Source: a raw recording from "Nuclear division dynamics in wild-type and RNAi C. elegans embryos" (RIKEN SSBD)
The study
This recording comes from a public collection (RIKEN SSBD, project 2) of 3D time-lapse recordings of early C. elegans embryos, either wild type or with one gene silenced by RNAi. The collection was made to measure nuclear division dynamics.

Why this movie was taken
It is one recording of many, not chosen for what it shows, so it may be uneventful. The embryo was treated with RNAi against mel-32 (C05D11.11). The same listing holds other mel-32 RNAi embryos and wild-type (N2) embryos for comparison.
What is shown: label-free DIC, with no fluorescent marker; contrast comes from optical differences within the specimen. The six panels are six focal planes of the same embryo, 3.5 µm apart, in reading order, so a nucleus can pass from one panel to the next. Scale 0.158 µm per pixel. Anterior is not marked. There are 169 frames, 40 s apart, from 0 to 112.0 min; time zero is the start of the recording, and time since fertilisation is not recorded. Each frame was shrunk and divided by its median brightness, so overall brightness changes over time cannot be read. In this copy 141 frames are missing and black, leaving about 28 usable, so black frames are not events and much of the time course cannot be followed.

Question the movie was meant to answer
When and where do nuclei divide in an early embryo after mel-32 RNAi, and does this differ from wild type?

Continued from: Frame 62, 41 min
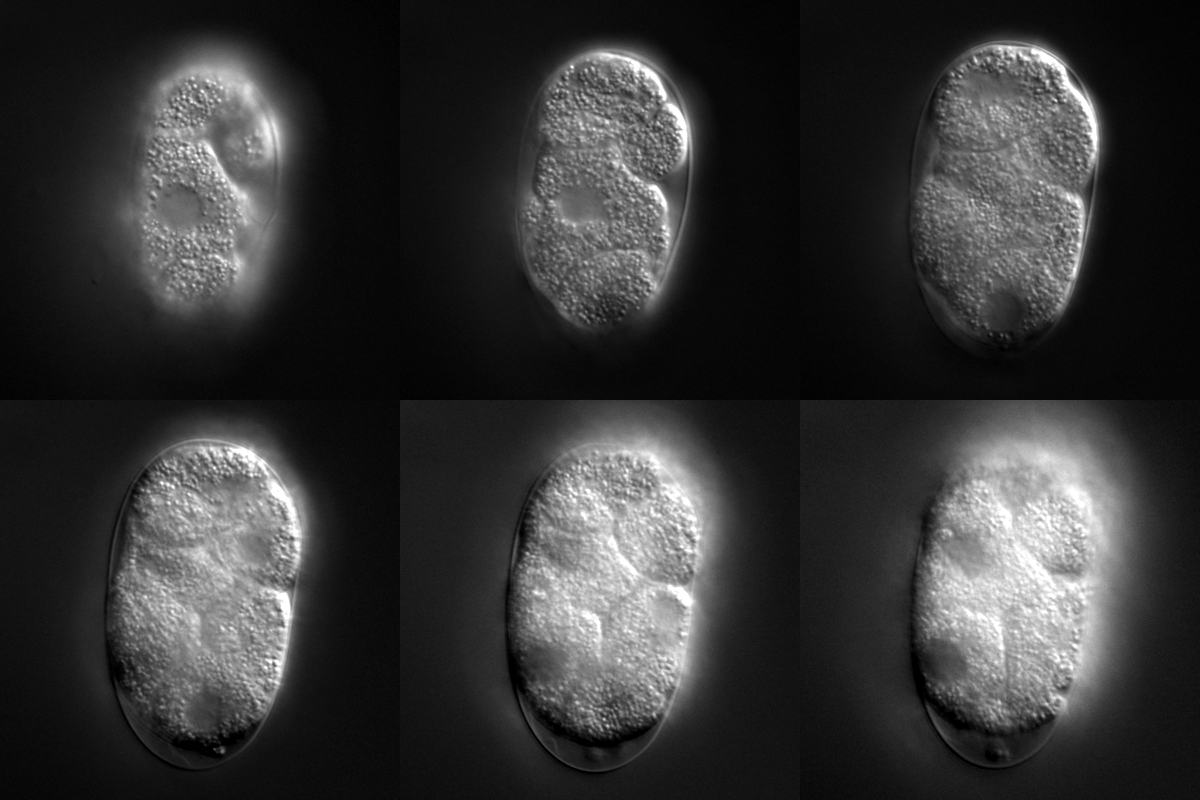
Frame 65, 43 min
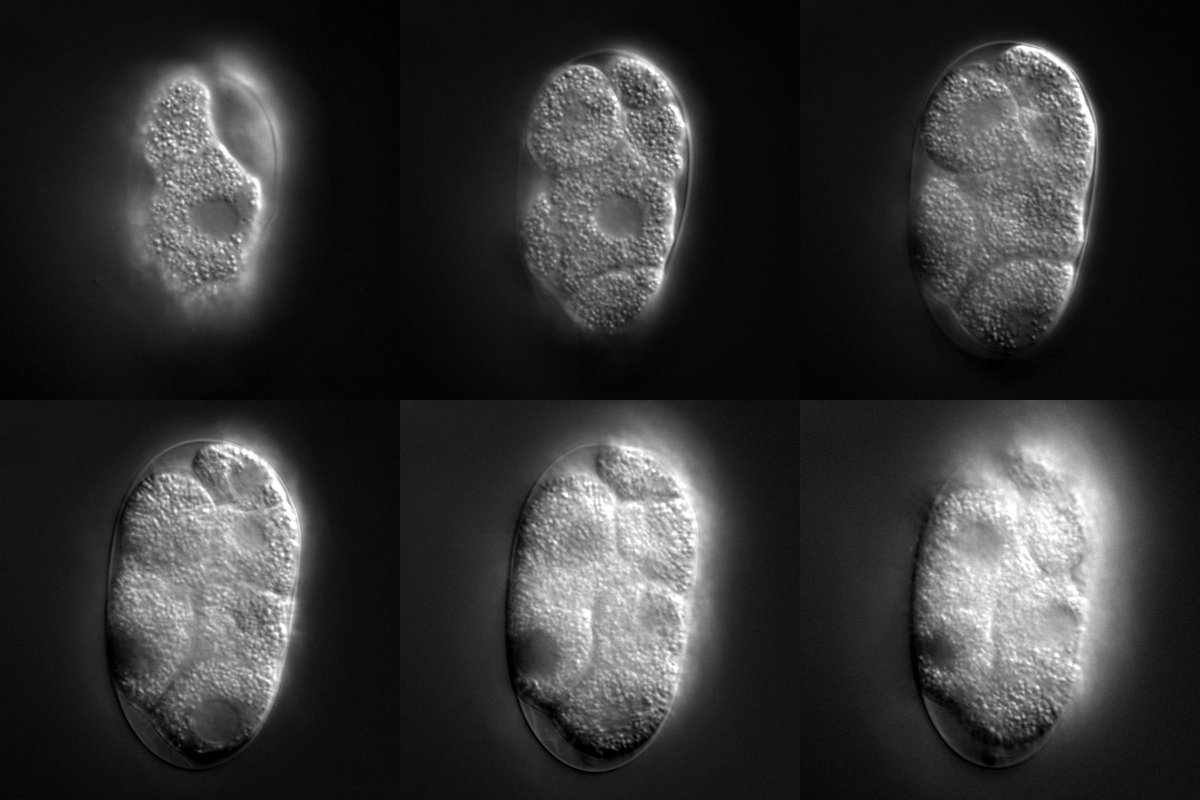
P2 has completed its asymmetric division over these two minutes, bringing the embryo to about eight cells. At the posterior end, where one broad cell lay across the embryo at 41 min, there are now two: a rounded cell with a hazy, re-forming nucleus on the dorsal side, probably C, and a smaller cell with its own nucleus at the tip, probably P3. Fluid fills the cleft between them and the shell, as expected when both round up after cytokinesis. E, with its nucleus, lies just ahead of P3.

The rest of the embryo has mainly repacked. The superficial middle cell, an ABp daughter, has carried its large nucleus toward one flank. The nucleus of the deep ABa daughter on the opposite flank has come up into shallower planes, while the nucleus opposite it, probably MS, now lies deeper. These linked shifts fit a partial turn about the long axis better than separate migrations, although changing contacts after P2's division could contribute.

The anterior cell keeps a single, well-outlined nucleus and is the other ABa daughter. P2 divided roughly 20 min after P1, at most a minute or two later than in two wild-type recordings, so mel-32 depletion shows no clear delay here.

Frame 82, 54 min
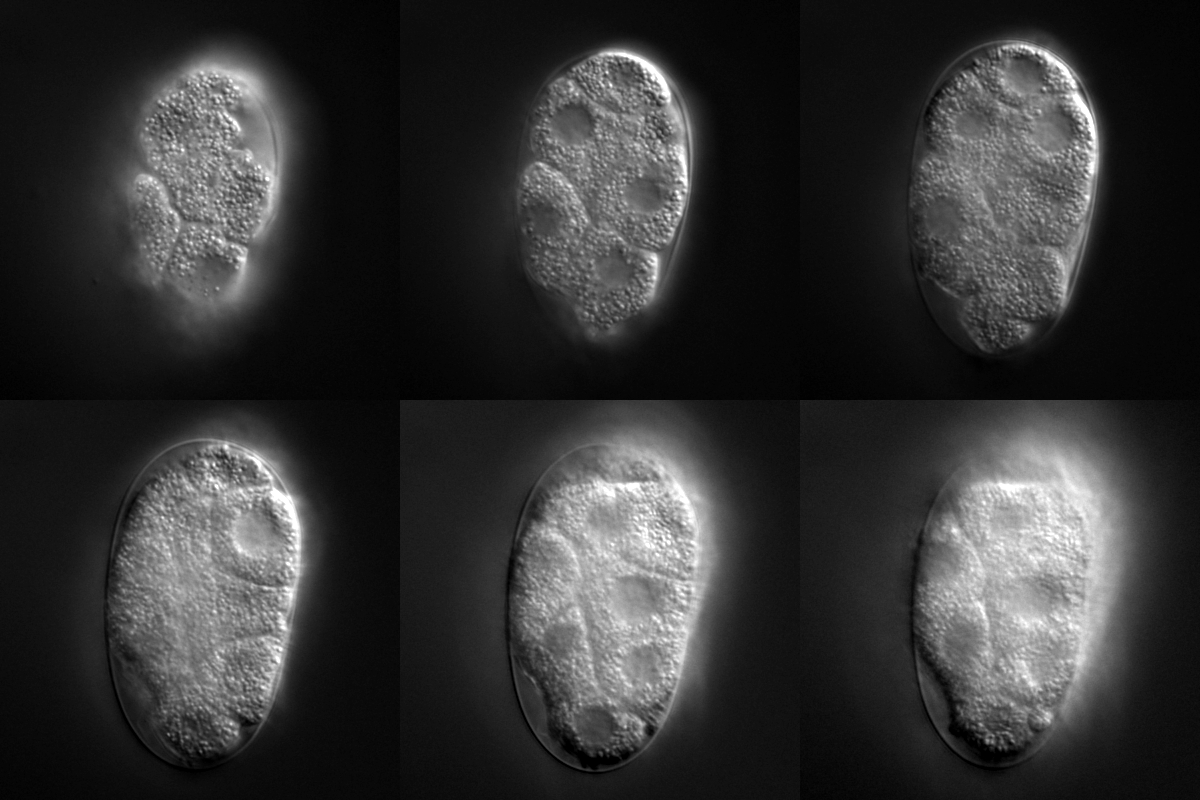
The embryo has completed another AB round and reached about the 12-cell stage. I count about twelve smooth nuclei across the planes at 54 min, although stacked, blurred nuclei make this approximate. That fits eight AB descendants plus MS, E, C and P3.

By 45 min the four AB granddaughters, in the shallow middle, on the deep flank and at the anterior end, had rounded around large, clear nuclei, suggesting they were nearing mitosis. By 54 min smaller cells fill these regions: the single anterior nucleus is replaced by several, including one in a small cell at the anterior tip near the polar body. The mitoses fell in the gap, so I cannot read their order or whether they were synchronous.

At the posterior end, C and the tip cell P3 each keep one nucleus. E and MS have not visibly divided; their probable nuclei, among the largest, lie along the flank ahead of P3, as expected because these lineages cycle more slowly than AB.

Total volume looks largely unchanged, so cleavage is partitioning maternal cytoplasm. Well-formed nuclei argue against gross replication failure after mel-32 RNAi. The AB granddaughters were still undivided 26 min after AB's furrow, and wild-type ones divide at about 27–28 min, so this round allows normal timing or a delay of several minutes.

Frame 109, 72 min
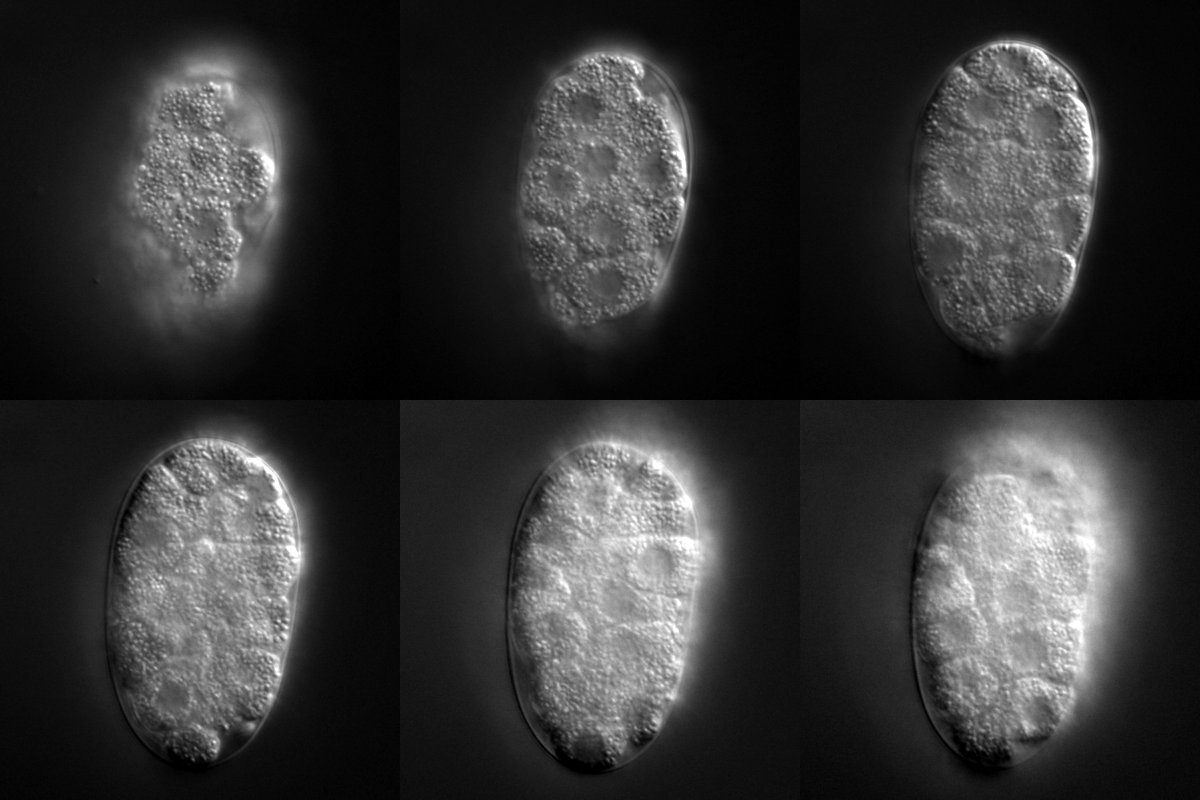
The embryo has gone through at least part of another division round, probably reaching roughly the 20–24-cell stage. Smaller granule-filled cells, many with smaller nuclei, have replaced the broad cells seen at 54 min. Five or more nuclei now lie in the second plane alone, with others deeper. Overlap prevents an exact count, and the mitoses fell within the gap, so their order and axes are lost.

At this count most AB descendants should have reached the sixteen-cell AB stage. Smaller nuclei are expected because cleavage divides a fixed maternal supply among more cells, leaving each less cytoplasm and less imported material. Cells at the anterior end have also spread into much of the fluid-filled gap along one flank, probably as division and adhesion repacked them. I cannot identify E's daughters or see ingression, so gastrulation cannot be called.

Many outlined nuclei suggest interphase in much of the embryo. An AB round within this 18 min gap argues against early arrest after mel-32 RNAi; in wild-type recordings this AB cycle lasts about 17 min, so a moderate or lineage-specific delay could still be hidden.

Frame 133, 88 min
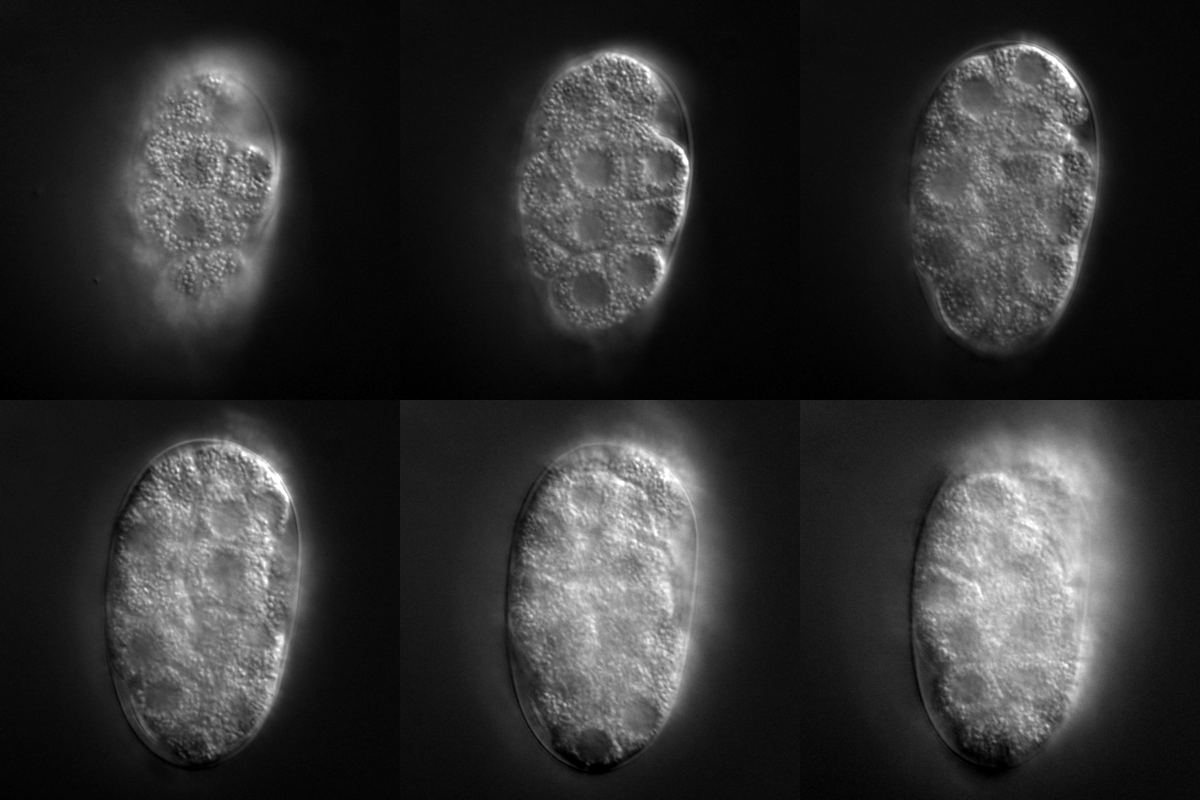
Many superficial cells are probably in the interphase after the last division round, and their nuclei are growing. In the shallow planes a similar set of nuclei can be followed approximately from 72 through 77 min; by 88 min several are larger and more sharply outlined. Continued nuclear import would cause this, so the small nuclei at 72 min were probably partly newly re-formed, not just small from cytoplasm partitioning.

Two flank cells now show nuclei in shallower planes, while the crisp nucleus seen on that flank in a deep plane at 72 and 77 min is gone. Fluid has opened between shell and cells there. A slight roll or repacking fits, but deep cells may also have divided. I see no clear ingression.

Some of the largest nuclei may be nearing mitosis. Without visible division for roughly 16 min, these cells fit the usual lengthening of AB cycles, so a mel-32 delay is neither shown nor excluded.

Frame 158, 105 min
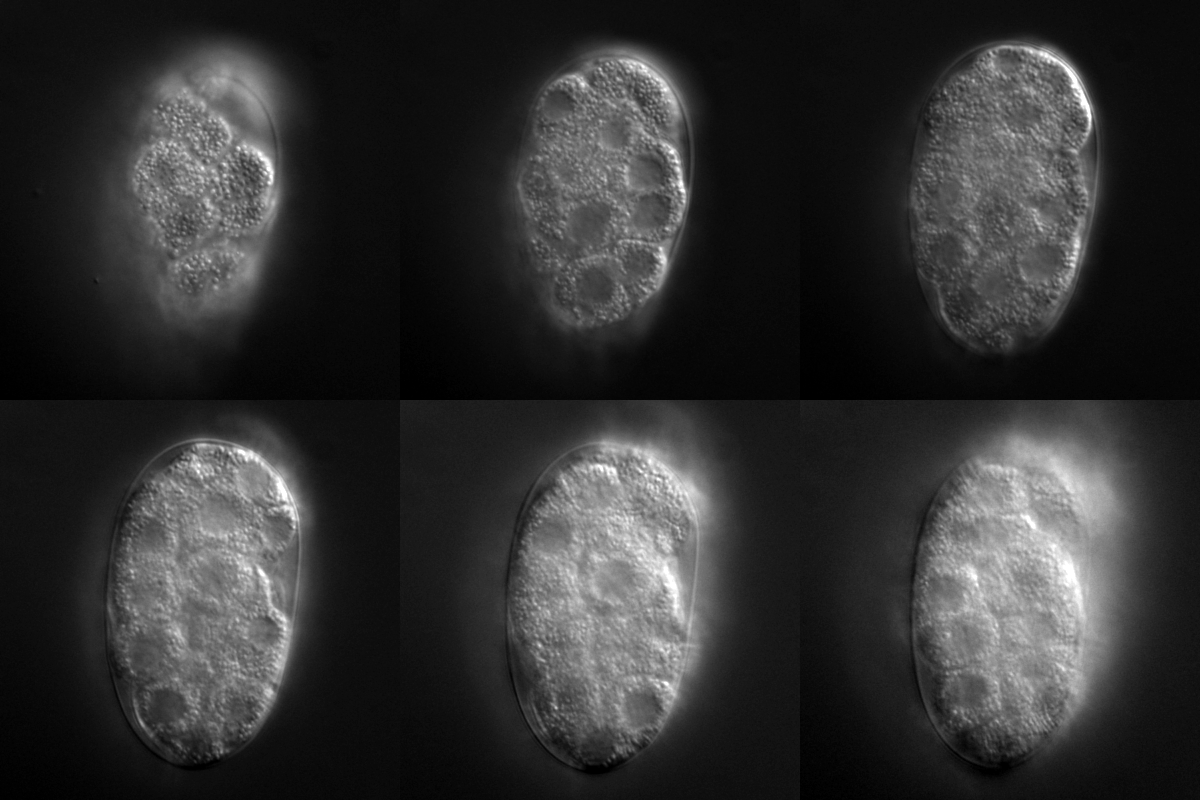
Most AB descendants have stayed in one long interphase. In the shallow planes, about five nuclei along one flank and at the anterior end keep the same arrangement at 88, 91, 95, 100 and 105 min. The intervals are too short for a division and regrowth to have been missed. Deeper, the stack of nucleated cells on one flank also persists, and the nucleus at the anterior tip, near the polar body, is still present though fainter. The first sign of a new round is in the shallow middle, where one large nucleus blurs at 100 min and is gone by 105 min, so that cell has probably entered mitosis. Its neighbours have domed, separate outlines, perhaps rounding before theirs.

A large nucleus now lies in the core of the embryo at middle depth, enclosed by the surface cells. In wild type, Ea and Ep are the first cells to move inside, at the 26-cell stage, and their cycle lasts about 40 min (PMC4152275). This could be one of them, but I cannot trace its lineage or see it ingress.

The shallow nuclei match those seen since 72 min, so this interphase has lasted at least 33 min. The comparable AB cycle takes only about 23–25 min, mitosis included, in three wild-type recordings of the collection. Slowed S phase after mel-32 depletion is a plausible cause, but nothing here reports replication.

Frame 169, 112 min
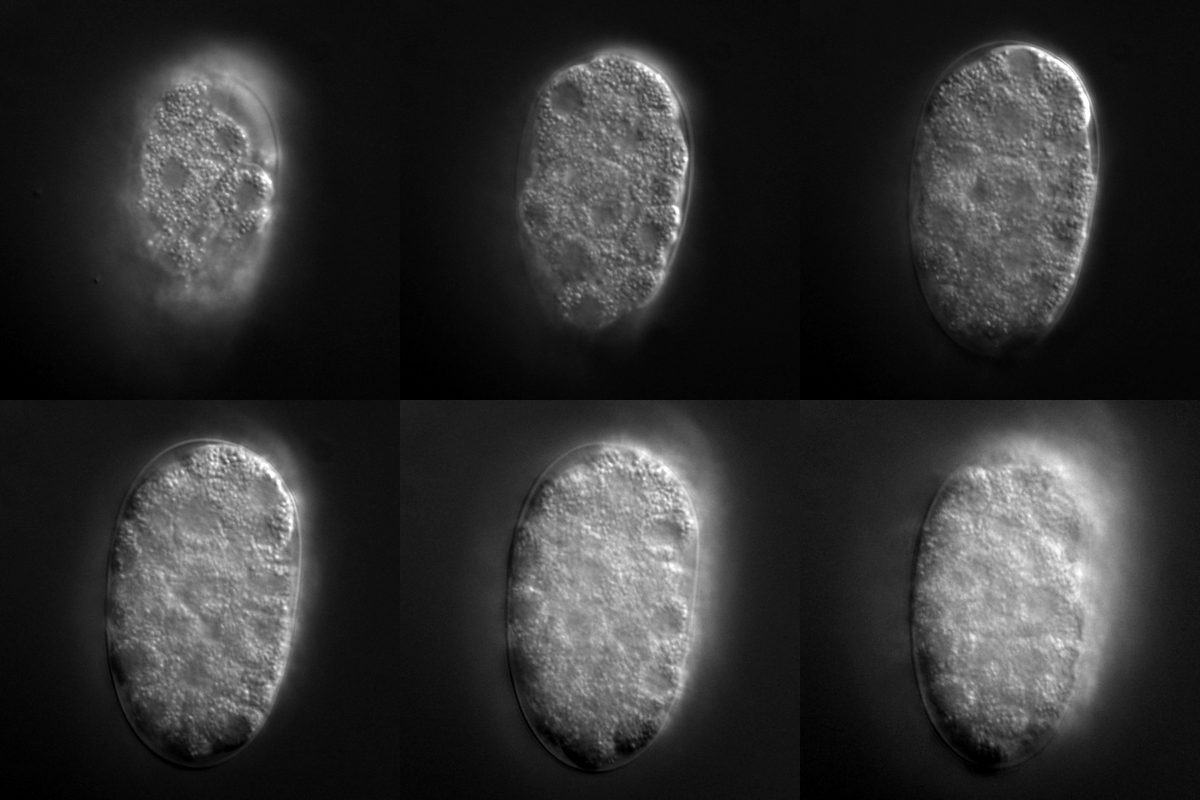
The delayed AB descendants are now dividing, one after another rather than together. Nuclei on the shallow flank lose their outlines between 105 and 110 min. The anterior cell's nucleus is still large at 109 min, is gone at 110 min, and smaller nuclei lie in the shallow planes by 111–112 min, as expected when envelopes have just re-formed. This supports pre-mitotic rounding in the earlier frame, although I see no clear spindle, and defocus could hide some nuclei.

Deeper, three nucleated cells now line the flank where fluid had separated cells from shell, while the row of nuclei on the opposite flank has faded, probably because these cells are in mitosis too. Repacking or a slight roll could contribute. The large core nucleus also loses its outline by about 111 min, which could be mitosis or movement out of focus. Ingression remains unclear.

The anterior AB descendant kept its nucleus from 72 min or before until about 109 min, at least 36 min. Comparable wild-type AB cells in this collection take about 23–25 min from one mitosis to the next, so this cycle was lengthened by around half or more. That fits slowed S phase after mel-32 depletion, but the division argues against arrest, and lineage tracing and temperature-matched controls are needed to prove the cause.

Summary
Early cleavage divides the maternal cytoplasm by rapid, growth-free cycles, while polarity sets daughter size and timing. The zygote was near mitosis at 0 min, elongated its granule-free zone by 3 min, and had furrowed into AB and P1 by 5 min. AB was furrowing at 19 min and largely divided by 21 min. P1 followed between 21 and 23 min, and round nuclei had re-formed by 26 min, first in ABa and ABp.

ABa and ABp were in anaphase at 33 min, with spindles pointing through the depth. They and EMS had divided by 41 min, when P2 was in mitosis; P2 split into C and P3 by 43 min, giving about 8 cells. I count about 12 cells at 54 min and estimate 20–24 at 72 min. The AB descendants then stayed in one interphase, their nuclei enlarging, until mitoses began between 100 and 105 min and spread through the shallow cells by 111 min.

The polar body and the division order place the anterior at the same end throughout. Names after about 54 min remain tentative.

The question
Partly. Division order and axes through the 8-cell stage look wild type: AB, then P1, then ABa and ABp, EMS and P2. Each early interval is at most a minute or two longer than in wild-type recordings of the same collection. In other work nucleotide depletion with hydroxyurea delays P1 more than AB (PMC5058509); here P1's lag of 2–4 min is near normal, so there is no sign of strong replication stress that early.

Later cycling is slower. AB descendants seen from 72 min kept their nuclei for about 30 to over 36 min before dividing, against a whole cycle of about 23–25 min in three wild-type embryos. Two other mel-32 embryos also lag: from the first two-cell nuclei to the division that makes sixteen AB cells took about 63 and 72 min, against about 54 min in wild type. Together these suggest slowing by mel-32 depletion that grows with successive cycles. Temperature differences between recordings could contribute, and knockdown was not confirmed. The other two mel-32 recordings stop before the next AB round, and this one ends before the reported arrest near 100 cells could be tested.

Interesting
1. The zygote leaves fluid gaps at both ends at 0 min, whereas the cells fill nearly the whole shell by 21 min. The change is clear; its cause is not. Elongation of AB and P1 along the shell during mitosis, changed cortical tension or altered osmotic balance could contribute. Membrane markers, volume measurements and myosin inhibition in mel-32 and control embryos would separate these.

2. Cells appear to turn together around the long axis between 26 and 33 min, and again between 41 and 43 min. This could reflect cortical flow or repacking that helps establish left–right arrangement. I am moderately sure of the movement, but not of its cause. Membrane and myosin imaging with lineage tracing would test it.

3. Early cycles are nearly normal but the cycle after 72 min is long, as if a maternal nucleotide store were being used up; this is a guess. A large nucleus in the embryo's core from 88 to about 110 min may be an internalised E daughter, but is untraced. Histone–membrane imaging could time each lineage and E-cell entry; a PCNA reporter, nucleoside feeding and RNAi-resistant mel-32 rescue would test whether S phase is prolonged by loss of mel-32.

